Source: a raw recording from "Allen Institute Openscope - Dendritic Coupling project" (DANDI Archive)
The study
Awake head-fixed mice, free to run on a wheel, watch Gabor-patch sequences and natural movies whose learned patterns are later violated. The project asks whether coupling between apical dendrites and cell bodies depends on how well visual input matches predictions.

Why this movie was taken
It is one of many sessions across mice, areas and depths. Female mouse 621602 (Rbp4-Cre;Camk2a-tTA;Ai93, 168 days old), posteromedial visual area (PM). Layer 5 pyramidal neurons express GCaMP6f (brighter when calcium rises). Two planes were imaged together at 11.2 Hz: left, nominal depth 5 µm, aimed at apical dendrites; right, 283 µm, aimed at cell bodies. Contrast is fixed but set separately (gamma 0.7), so brightness cannot be compared between panels; bright cells can ghost in the other panel. Motion-corrected and denoised by the authors; 3 raw frames averaged per frame, 160 frames, 0 to 42.55 s, blurring fast events. Scale not recorded. Stimuli: 'flower' forward then reversed 0.7–9.8 s; 'worms' forward then reversed 10.8–19.8 s; 'worms' forward 20.8–29.8 s; 'Touch of Evil' reversed 30.8–39.8 s; 'worms' reversed from 40.8 s; blank screen between. Mean running speed 0–1 cm/s.

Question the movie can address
Does fluorescence in either plane change over time, where, and with any relation between planes or to the stimuli?

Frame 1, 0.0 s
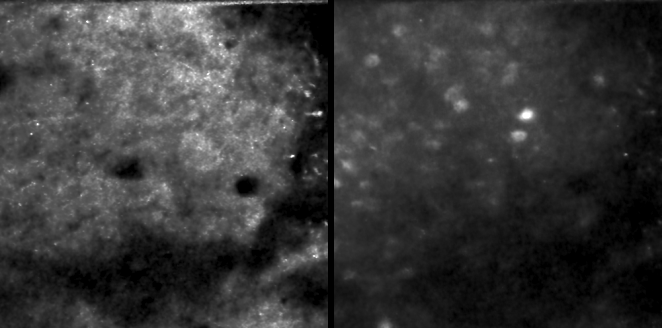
Layer 5 pyramidal neurons, the main output cells of cortex, span the two planes: their cell bodies lie deep and collect mostly local and feedforward input, while their apical trunks climb to tufts in layer 1, where feedback from higher areas arrives. In other work, back-propagating spikes and dendritic calcium spikes link the two compartments, and calcium entering in either brightens GCaMP6f. The experiment asks whether that link changes when learned visual sequences are violated.

Near the surface, the labelled tufts form a dense, grainy felt with scattered bright points, probably short stretches of dendrite, so single branches can rarely be assigned to a cell. The dark holes and broad dark bands are probably blood vessels, which exclude the indicator and shadow tissue below, though a curved surface leaving the focal plane could add to the bands.

In the deep plane, a sparse set of rounded somata stands above diffuse neuropil. One is far brighter than the rest, with a moderately bright neighbour beside it and a touching pair farther away. The screen is still blank, so any activity here would be spontaneous or left over from earlier stimuli. A single frame cannot separate raised calcium from strong GCaMP6f expression; the brightest cell could be either.

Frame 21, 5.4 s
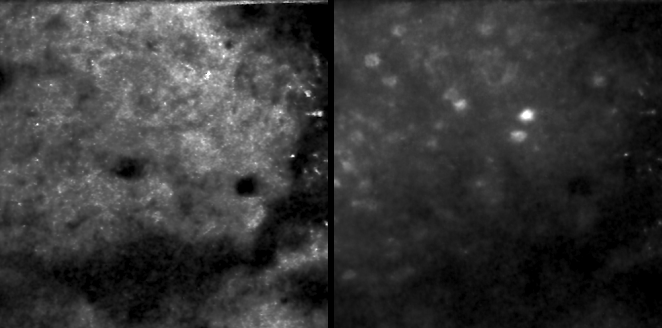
Individual layer 5 neurons fire at separate moments while the flower movie plays. Near movie onset, a soma close to the brightest cell flares, then fades within about a second. The timing is too tight to separate a visual response from spontaneous firing. Around 4.5 s, one member of the touching pair brightens sharply while its partner barely changes, and two smaller deep profiles rise with it. The two small ones have largely faded by 5.4 s, while the touching cell keeps about a third of its rise. Such brief transients probably follow short spike bursts, with the fall reflecting calcium clearance and slow GCaMP6f unbinding. The near-simultaneous rise could mean shared input or chance.

The brightest cell dims steadily to about 4.3 s, then climbs back within a second, so changing calcium contributes to its signal. Its neighbour stays steady, suggesting a high baseline.

The tuft felt shows no matching broad rise. A small cluster of points brightens at 5.4 s, in step with the brightest cell's recovery. It lies to one side of that soma rather than directly above it, so simple crosstalk is unlikely; it could be part of that cell's own tuft, but one coincidence cannot show this.

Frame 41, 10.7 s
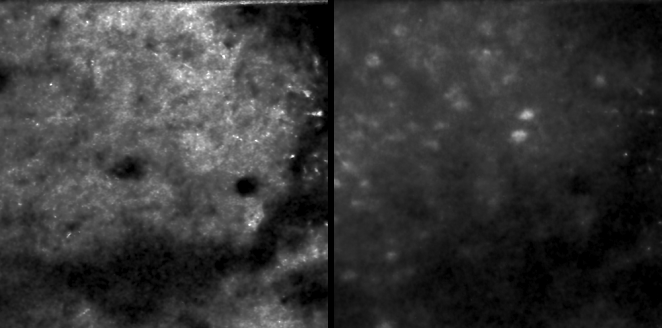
Layer 5 neurons keep firing sparsely and one at a time, with no population-wide response to the rest of the flower movie or its end. The brightest cell dims gradually from 5.4 to 9.9 s, then partly recovers during the blank. GCaMP6f usually decays within about a second after a short burst, so this slow fall suggests that firing tapered off rather than stopped. Its neighbour barely changes, which argues against a shared focus shift.

A soma at one side of the group flares at 5.6–5.9 s and is already falling by 6.2 s. Another, with a branched process at its edge, brightens briefly around 7.8 s. One far from the cluster starts rising by 9.4 s, peaks at 9.6 s and fades by 10.7 s. It therefore leads movie offset at 9.8 s and cannot be an off response. The active touching cell settles by about 7–8 s.

The bright tuft cluster is nearly gone by 6.2 s. A short tuft streak lights at 7.8 s, in the same frames as the branched soma, and a row of beads along one dendrite or axon lights at 9.4–9.6 s with the distant soma. A further streak begins at 10.7 s. These are probably local dendritic calcium signals. The two coincidences fit coupled compartments, but each is single so far.

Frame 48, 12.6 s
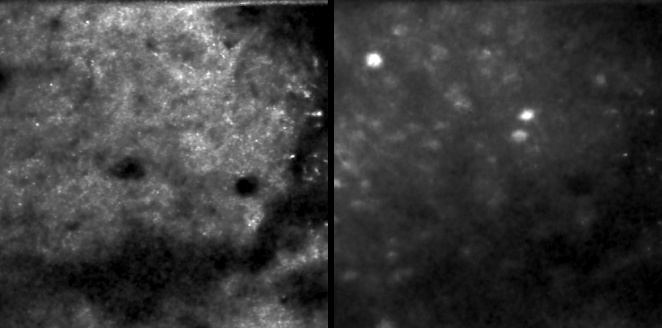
Several layer 5 neurons raise their calcium soon after the worms movie begins at 10.8 s, but at different times. The brightest cell is already climbing at 11.0 s, peaks near 11.8 s, then eases down, as if it fired repeatedly rather than in one burst. Its partial recovery had begun during the blank, so the movie may not have started it. Its neighbour again stays flat. A small profile flares sharply at 11.5 s, and another soma jumps at 12.6 s. That last cell had looked ring-like, as expected when GCaMP6f is kept out of the nucleus, and probably has just fired a strong burst.

In the tufts, the streak seen at 10.7 s and a second one peak near 11.0 s and largely fade by 11.8 s, while a soma at the field's edge, roughly beneath them, rises strongly to an 11.2 s peak. A tuft cluster also brightens at 11.0–11.5 s as the brightest cell climbs. It is the same cluster that brightened at 5.4 s, when that cell last rose, and a short curved branch near it joins in. The repeat favours tuft and soma belonging to one neuron, with calcium rising in both compartments together, although no connecting trunk is visible. The 12.6 s burst has no obvious tuft counterpart.

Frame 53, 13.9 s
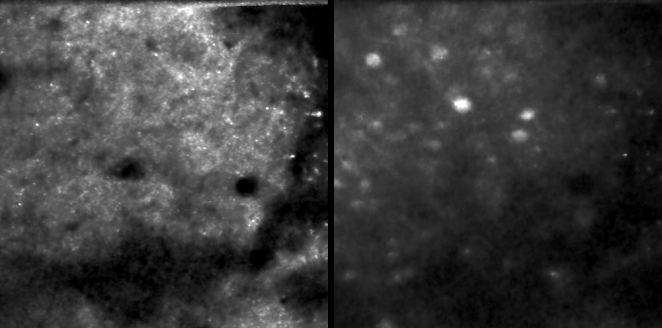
Layer 5 activity passes from one neuron to another about two to three seconds into the worms movie. The soma that burst at 12.6 s holds its peak through 12.8 s, then falls to about half its rise by 13.9 s, as expected when a short burst ends and calcium is cleared. One member of the touching pair starts rising at 13.1 s and climbs until 13.9 s, while its partner stays dim. GCaMP6f rises much faster than this after a single burst, so the cell probably kept firing and calcium accumulated. Another soma nearby brightens by 13.9 s, and two small deep profiles flicker on separately. The early bright cell eases down further; its neighbour remains flat.

The tuft felt now brightens slightly as a whole, together with the diffuse deep signal, continuing a slow drift upward from about 12 s. This probably reflects many weakly active processes, though a small depth shift cannot be ruled out. One isolated tuft point brightens sharply at 13.1 s and loses more than half its rise by 13.9 s, alongside a small deep profile almost directly beneath it that peaks at 13.4 s. This could be dendrite–soma coupling, but crosstalk between planes could also produce it. Nothing ties these events to particular movie content.

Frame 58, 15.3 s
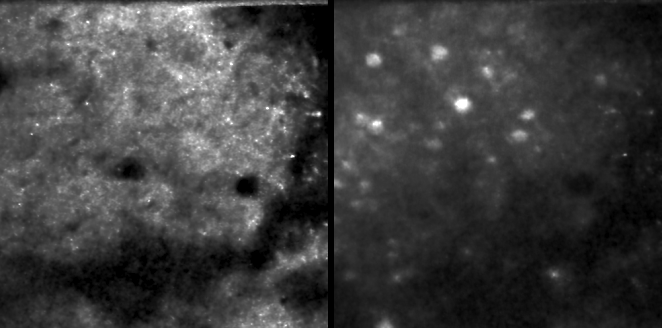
Layer 5 neurons keep taking turns while the diffuse signal around them goes on rising. Two somata near the edge of the group brighten together at 14.2–14.5 s: the one already active since 12.6 s returns quickly to its earlier level, while the other declines more slowly, probably because its firing lasted longer. As they fade, a third soma rises at 14.5 s and peaks around 14.7–15.0 s. At 15.3 s two adjacent profiles at the opposite flank flare abruptly, which suggests fresh bursts with shared input, or signal spilling from one into the other. The movie may reverse at about its midpoint, near 15.3 s, but the exact switch is not given and one coincidence cannot show a response.

The active member of the touching pair stays bright throughout while its partner stays dim, so its firing probably continues.

The tuft felt brightens a little more, in parallel with the deep neuropil, and scattered points flicker, without a clear local counterpart to these somatic events. The point noted at 13.1 s stays flat when the deep profile near it flares strongly at 15.3 s, so neither crosstalk from that profile nor a fixed dendrite–soma link explains it. Other bright tuft points near the dark border do have faint matches at the same deep positions, so crosstalk affects those.

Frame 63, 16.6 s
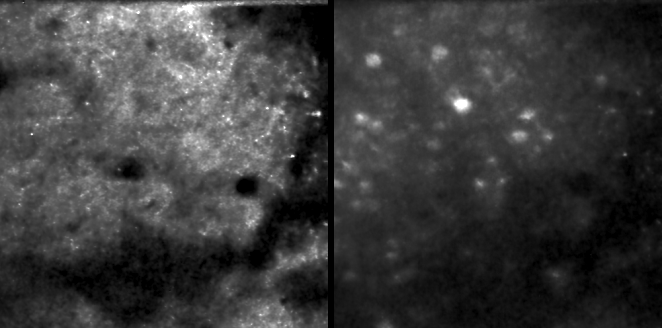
Layer 5 neurons keep handing activity on, and the two adjacent profiles that flared at 15.3 s now look like separate sources. One nearly reaches its peak at 15.3 s and is falling by 15.8 s, while the other becomes intense only at 15.5 s, holds to 15.8 s and then decays through 16.6 s. This staggered order weakens the earlier spillover idea and fits separate bursts a few hundred milliseconds apart.

A soma across the group dims quickly after 15.3 s while a branched process beside it brightens, peaking near 15.5–15.8 s before fading. The process lies where the branched soma lit at 7.8 s, so it probably belongs to that cell. New small profiles then brighten: one beside a pair of somata peaks near 16.3 s, apparently joined by a thin process to the brightest cell, and others deeper in the group appear at 16.3–16.6 s. The brightest cell itself turns upward from its low at 16.1 s, probably through renewed firing.

The tuft felt and the deep neuropil reach their broad maximum around 15–16 s and then begin to fall. The excess is roughly a tenth in the tufts and a fifth in the deep plane above the signal at 11 s. Because it had been building since about 12 s, a reversal near 15.3 s cannot have started it. Rising arousal is one possible cause: recorded running is still close to zero.

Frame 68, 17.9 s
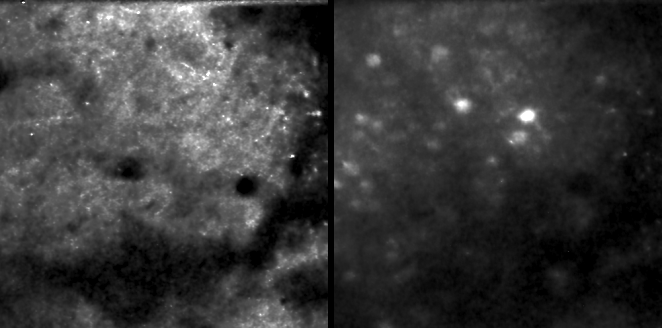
The brightest cell of the opening frames now builds up calcium for more than a second, while the active member of the touching pair winds down. The rising soma sits above its steady neighbour, beside the small profile that peaked near 16.3 s. It climbs from 16.6 s, is strong by 17.1 s and is still at its brightest at 17.9 s, so it probably fired repeatedly, with GCaMP6f summing successive bursts; display saturation hides anything further. The neighbour's body stays nearly steady, arguing against a focus shift, though a tiny point flares at its edge from 17.7 s, perhaps a crossing dendrite or axon. The touching cell fades gradually after 16.9 s, as if its long firing tapered off.

Of the two small profiles deeper in the group, one dims by 16.9 s as the other peaks, and both are nearly gone by 17.1 s, so they are probably separately active.

In the tufts, the broad brightening recedes, but the cluster and the short curved branch that lit at 11.2 s brighten again towards 17.7–17.9 s as the brightest cell rises. The cluster also accompanied that cell's rise at 5.4 s. Three matching rises make coupled dendrite and soma of one neuron the likeliest reading, although no trunk is visible. No change in the movie is known here that would explain the ramp.

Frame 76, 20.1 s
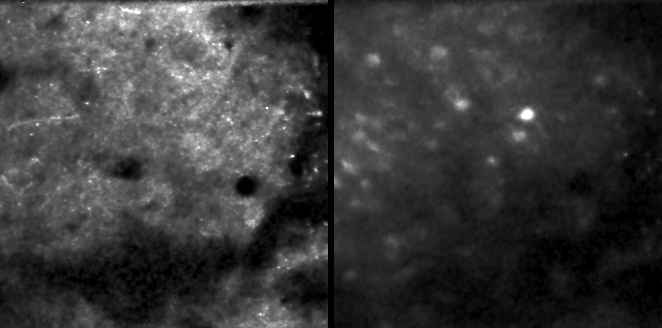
Two layer 5 neurons fire separate brief bursts late in the worms movie, and then a tuft branch becomes active as the movie ends. A soma at the flank of the group flares by 18.2 s and fades over roughly the next second. A smaller one deeper in the group is still quiet then, is bright by 18.7 s and has dimmed by 19.8 s. Both follow the fast-rise, slower-fall shape expected of GCaMP6f after a short burst. The brightest cell stays intense after its ramp, so its firing probably continues, while the point at its neighbour's edge is gone by 18.7 s.

In the tufts, the cluster and curved branch linked to the brightest cell peak at 18.2–18.7 s and fade by about 19.3 s, although the soma stays bright; thin branches may clear calcium sooner, or later spikes may not reach them. A long thin process, previously faint and beaded, brightens along its length from about 19.3 s to 20.1 s. It is probably a dendrite carrying an extended calcium signal, though it could be an axon. A deep oblique process and a soma roughly beneath it also brighten by 20.1 s. Their different orientation argues against simple crosstalk, but no trunk links them. The rise begins before movie offset, so offset alone cannot explain it.

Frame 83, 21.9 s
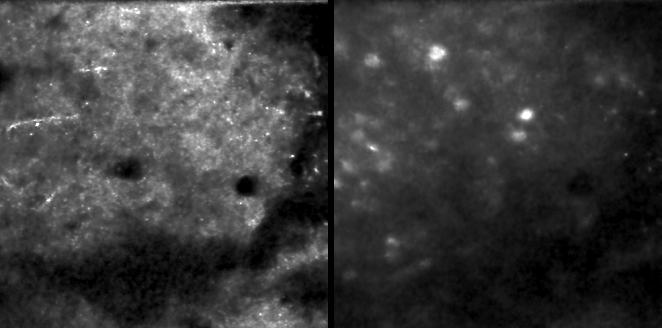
Layer 5 neurons fire separately during the blank and again after the worms movie restarts at 20.8 s. A flank soma and an elongated deep process beside it brighten strongly by 20.3 s, and the soma falls back towards baseline by 21.4 s. A distant soma flares at 20.6 s, before movie onset, then fades. A third bursts abruptly at 21.9 s, about a second after onset, too late to look like a simple onset response. The brightest cell, which had ramped up earlier, begins to ease only after about 21 s, while its neighbour changes little. The touching cell keeps fading.

The long tuft process flares at 20.3–20.6 s, dims, and brightens again at 21.9 s, and a short horizontal tuft process follows it both times. The elongated deep process has the same two peaks, but the flank soma stays dim at the second, so that soma probably does not drive it. The repeat makes shared calcium signals more likely than one coincidence did: these could be parts of one cell, though no trunk links the planes. A different short tuft process lights only at 21.9 s, and the whole felt brightens slightly then with the deep neuropil, so shared input remains possible.

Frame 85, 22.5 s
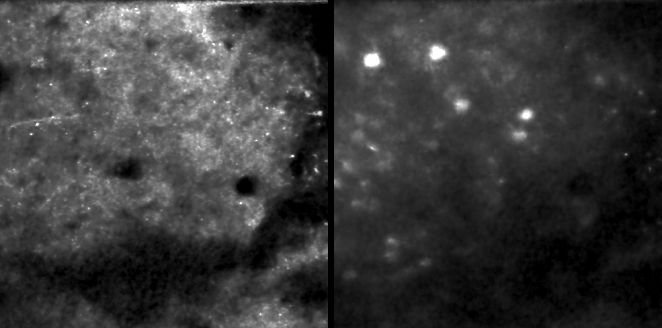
A layer 5 neuron at the edge of the group fires a strong burst about 1.4 s into the restarted worms movie. Its soma is moderate at 21.9 s, intensely bright by 22.2 s and still bright at 22.5 s, so firing may continue, although display saturation could hide an early decline. This is the ring-like cell that burst at 5.9 and 12.6 s. The soma that burst at 21.9 s brightens further by 22.2 s. The brightest cell and its neighbour barely change, arguing against a focus shift. The active touching cell rises by 22.5 s. The overlap could reflect shared drive from the movie, but one presentation cannot separate that from chance.

The tuft felt and deep neuropil share a small, brief brightening that peaks at about 22.2 s, so both compartments of the population are transiently more active with these bursts. A small tuft patch flashes at 22.2 s, away from both bursting somata, while a glow directly above the edge soma is probably crosstalk. The long process and the short ones active at 21.9 s fade by 22.5 s, and the elongated deep process dims alongside them, extending their shared time course. This mildly supports related signals, but none can be assigned to a soma here.

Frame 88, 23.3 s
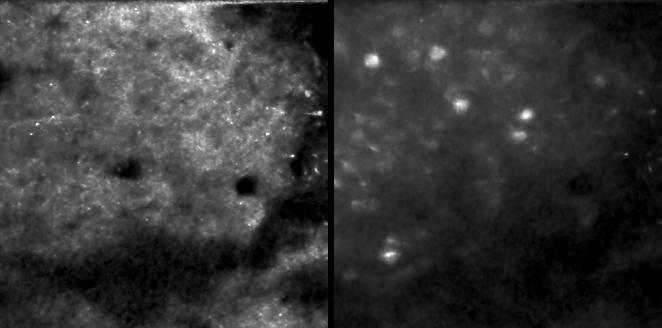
The two layer 5 neurons that were strongly active at 22.5 s now wind down, and the activity passes to others. One soma has clearly dimmed by 22.7 s. The other stays intense then and falls by 23.0–23.3 s, so its firing may have lasted longer, although display saturation could hide an earlier decline. The touching cell between them and the brightest cell peaks near 22.7 s and then fades, so its earlier modest rise was the start of a separate burst. A distant, small deep profile, one of a close pair, brightens at 23.0 s and strengthens by 23.3 s, while its companion changes much less. It is probably a fresh burst in one cell. The brightest cell eases slowly while its neighbour stays steady, so a focus shift is unlikely.

The long tuft process fades further as the elongated deep process dims, extending their shared course, though both could simply be decaying from the 21.9 s event. The slight brightening of the whole felt has also passed. The tufts offer no clear counterpart to the new somatic bursts, and nothing ties this staggered sequence to particular movie content.

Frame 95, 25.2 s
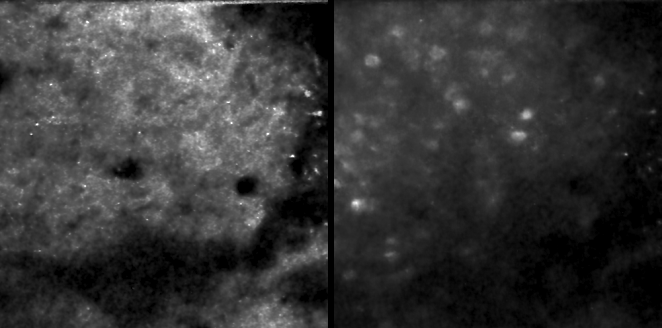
Most of the recently active layer 5 neurons return towards baseline, and then one new cell bursts. The edge soma and two others among the active group dim smoothly from 23.3 s, leaving ring-like bodies as calcium falls and GCaMP6f's exclusion from the nucleus shows again. The distant small profile fades faster, much of it gone by 24.1 s, probably after a shorter burst. The brightest cell eases down while its neighbour holds steady.

One of two adjacent flank profiles is dim at 24.6 s, flares by 24.9 s and is still bright at 25.2 s, while its companion changes much less, so it is probably a separate source. This is about 4.1 s into the movie. The flank pair that flared about 4.5 s into the first worms presentation lies elsewhere in the group and stays quiet now, so the same movie passage does not recruit the same cells on the repeat.

The long tuft process fades to isolated beads and the elongated deep process dims with it, consistent with both simply decaying. No clear tuft event accompanies the new burst.

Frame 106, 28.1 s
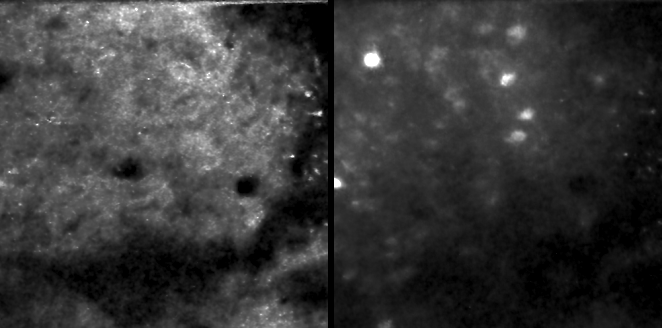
Layer 5 firing passes between single neurons and then overlaps in several. The flank burst has largely faded by 25.7 s, and a small deep profile brightens around 26.0 s and dims by 26.8 s. A soma at the field's edge starts rising at 26.5 s, is intense by 26.8 s and stays so through 28.1 s, probably through continued firing. Another soma peaks near 27.8 s and is easing by 28.1 s. The ring-like cell and a second soma begin rising at 27.8 s and are very bright at 28.1 s, as the original brightest cell climbs again. Its neighbour holds steady, so a focus shift is unlikely. The three rises could reflect shared input to the network, but no known stimulus transition falls here.

In the tufts, short processes begin brightening at 26.5 s, in the same frame as the edge soma, strengthen at 26.8–27.0 s and fade by 27.6 s. The shared onset permits coupling to that cell, with thin branches clearing calcium before a soma that keeps firing; a separate dendritic event is also possible. A spot directly above the soma is probably crosstalk. The tuft streak that lit at 11.0 s flashes again at 27.0 s, as the soma at the field's lower edge, its companion then, rises to a 27.3 s peak, which supports a link between them. No clear tuft event has yet accompanied the 28.1 s bursts.

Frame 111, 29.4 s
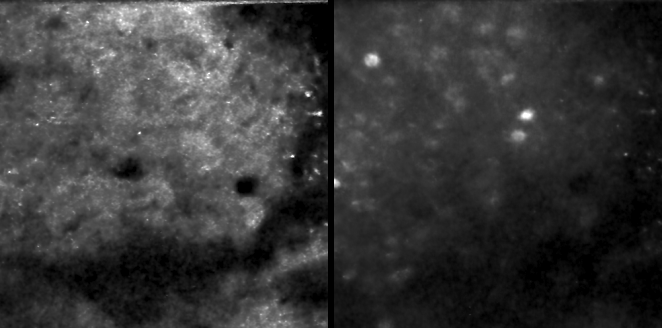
Three layer 5 neurons that were active together at 28.1 s now separate, which suggests that any shared drive was brief. The ring-like cell stays intense through about 28.6 s, then dims steadily and shows its darker nucleus again, while the second soma has lost much of its signal by 28.6 s, probably after a shorter burst. The original brightest cell instead climbs until about 28.4–28.6 s and remains bright at 29.4 s, probably because it keeps firing. Its neighbour stays flat. The edge soma fades, fastest after 28.9 s.

The tuft cluster and short curved branch that brightened with the brightest cell's rises near 11 and 18 s light up again at 28.4–28.6 s and fade by about 28.9–29.2 s; the cluster had also lit at 5.4 s. They peak with the brightest cell, just as the second soma is already dimming, so although the branch lies roughly above that second soma, the brightest cell is the better match. Their shape and offset argue against crosstalk. Back-propagating spikes or a dendritic calcium spike in that cell could explain the pattern, though no trunk is visible. All of this precedes movie offset at 29.8 s.

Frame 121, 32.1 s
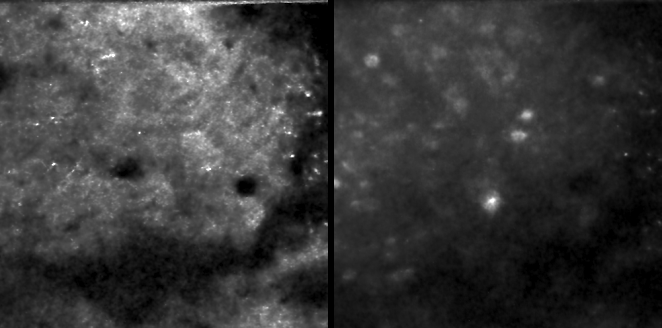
Layer 5 activity falls to a lull across the blank, then one quiet neuron bursts strongly while several tuft branches light up. The brightest cell dims until about 31.3 s, as expected when sustained firing stops, beside its steady neighbour. A flank soma and one at the far edge of the group flare by 30.0 s and fade within about a second. The far one had been rising for several frames before movie offset at 29.8 s, and the flank one was starting by 29.7 s, so offset is unlikely to have triggered them.

No burst marks the onset of "Touch of Evil" at 30.8 s. An isolated deep cell, still faint at 31.6 s, is intense by 32.1 s; it is the small profile that lit weakly at 26.0 s. Its filled centre and fuzzy halo, rather than a dark nucleus, suggest the plane cuts the cell's top or the base of its apical trunk.

By 32.1 s, scattered tuft branches also brighten, including a short process and an oblique one. Their shapes argue against crosstalk, and their rise and fall follow the bursting cell closely, as expected of a calcium signal spreading through one tuft. Only one of these tuft points had brightened at 26.0 s, when the cell's rise was weaker. Without a visible trunk, separate cells sharing input remain possible.

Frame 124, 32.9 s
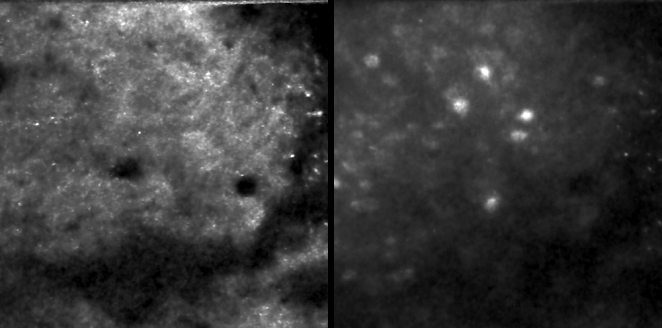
Firing passes from the isolated deep neuron to two others in the group, then to the brightest cell, about two seconds into "Touch of Evil". The isolated cell stays intense through 32.4 s and clearly dims by 32.9 s, as calcium clears after its burst. Two previously dim somata become bright together by 32.6 s, one with a slight lead at 32.4 s, and both stay bright at 32.9 s, probably because firing continues. The leading cell burst once before, near 14.7 s, and the other is the active member of the touching pair. The brightest cell rises clearly at 32.9 s, beside its steady neighbour. The joint rise could reflect input shared by the pair, but one presentation cannot tie it to the movie.

The short and oblique tuft processes peak at 32.1–32.4 s and fall by 32.6–32.9 s, slightly ahead of the isolated soma. Their overlap favours coupling to that cell, with faster clearance in thin branches, though separate dendritic events would also fit. The tuft cluster that has repeatedly accompanied the brightest cell starts to brighten again at 32.6–32.9 s as that cell rises. The two other somatic bursts have no clear tuft counterpart.

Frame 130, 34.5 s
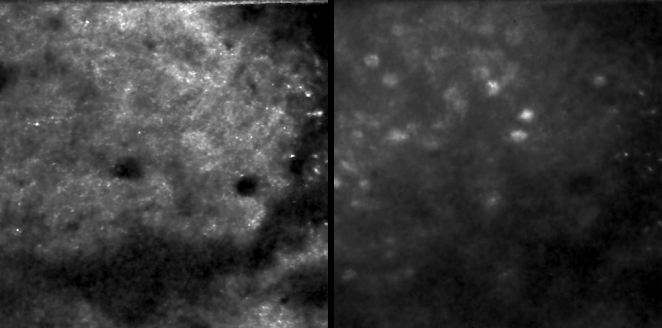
The two layer 5 neurons active together at 32.9 s stop firing strongly, and two others take over about 3.5 s into "Touch of Evil". Both somata lose most of their added signal by about 33.7–34.0 s. That similar decline suggests their bursts ended nearly together and calcium was cleared at GCaMP6f's usual pace. The isolated deep cell fades too, leaving a small core. The brightest cell stays high to about 33.7 s, then eases beside its steady neighbour, so its firing probably tapers.

A soma touching the upper member of the fading pair is faint at 33.7 s, peaks near 34.3 s and is slightly dimmer by 34.5 s. It is the cell with the branched edge that lit at 7.8 and 15.8 s, and its uneven, notched body fits GCaMP6f kept out of the nucleus. A distant elongated profile brightens by 34.3 s alongside it, so shared input or chance is possible.

In the tufts, the cluster linked to the brightest cell peaks at 33.2 s and fades by about 33.7 s. It has now brightened at each of that cell's five rises, near 5.4, 11, 18, 28.6 and 33.2 s, which is good evidence that tuft and soma are coupled, most simply as one neuron. The curved branch responds only weakly this time, so the dendritic signal varies between events. No clear tuft counterpart marks the newly active somata.

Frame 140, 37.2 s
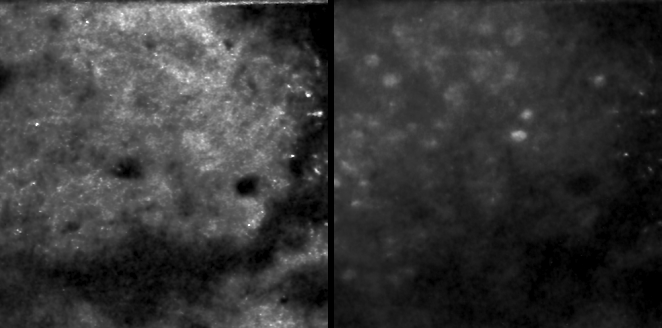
Layer 5 activity sinks into a lull midway through "Touch of Evil", with only two modest new events. The notched soma and the distant elongated profile that were bright at 34.5 s both lose most of their added signal by 35.1 s, as expected when short bursts end and GCaMP6f releases calcium. A soma at the flank of the group, one of the small profiles that rose at 4.5 s, brightens by 35.1 s, holds through about 36.4 s and then eases, probably from a little continued firing. A diffuse profile beside the notched soma rises at 36.4 s and is already fading at 36.7 s, which fits a brief, weak burst. It is centred about half a cell width from the soma active at 32.9 s, which itself keeps declining, so it is probably a different, overlapping cell.

The brightest cell declines steadily until it is clearly dimmer than its steady neighbour, confirming that much of its earlier brightness was activity-related calcium rather than strong expression alone. The isolated deep core also fades.

The tufts show little beyond scattered point flicker and no clear counterpart to either event. The cluster linked to the brightest cell stays dim along with it. No known stimulus transition falls here.

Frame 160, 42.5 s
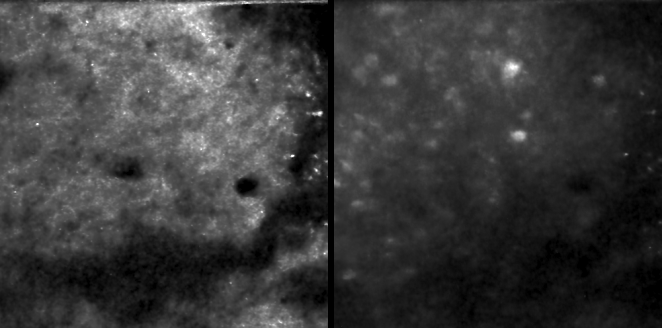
Layer 5 neurons stay quiet through the end of "Touch of Evil", then fire in turn around its offset and into the reversed worms movie. The original brightest cell fades almost to background beside its steady neighbour, so its firing has probably stopped. The flank soma that was mildly active at 35–36 s is still low at 39.6 s, jumps in the first frame after movie offset at 39.8 s, peaks at 40.1 s and then eases. The timing fits an off response, but earlier rises in this cell at 4.5 and 36 s followed no transition, so chance remains open.

About 0.9 s after the 40.8 s onset, two touching profiles are bright together, the lower one more strongly; the upper is the ring-like cell, only weakly raised. Both have dimmed by 42.5 s. By then another soma, diffuse at 41.7 s, is intense with a hazy surround, probably from a strong fresh burst. It lies where a soma flared just after the first movie began, so the same neuron has probably fired again, now about 1.5 s after onset and during a different movie.

The tufts show only isolated point changes, with no clear counterpart to these bursts. Across the recording, repeated pairing links one soma to a nearby tuft cluster, while most other bursts have no assignable dendrite and no stimulus response repeats.

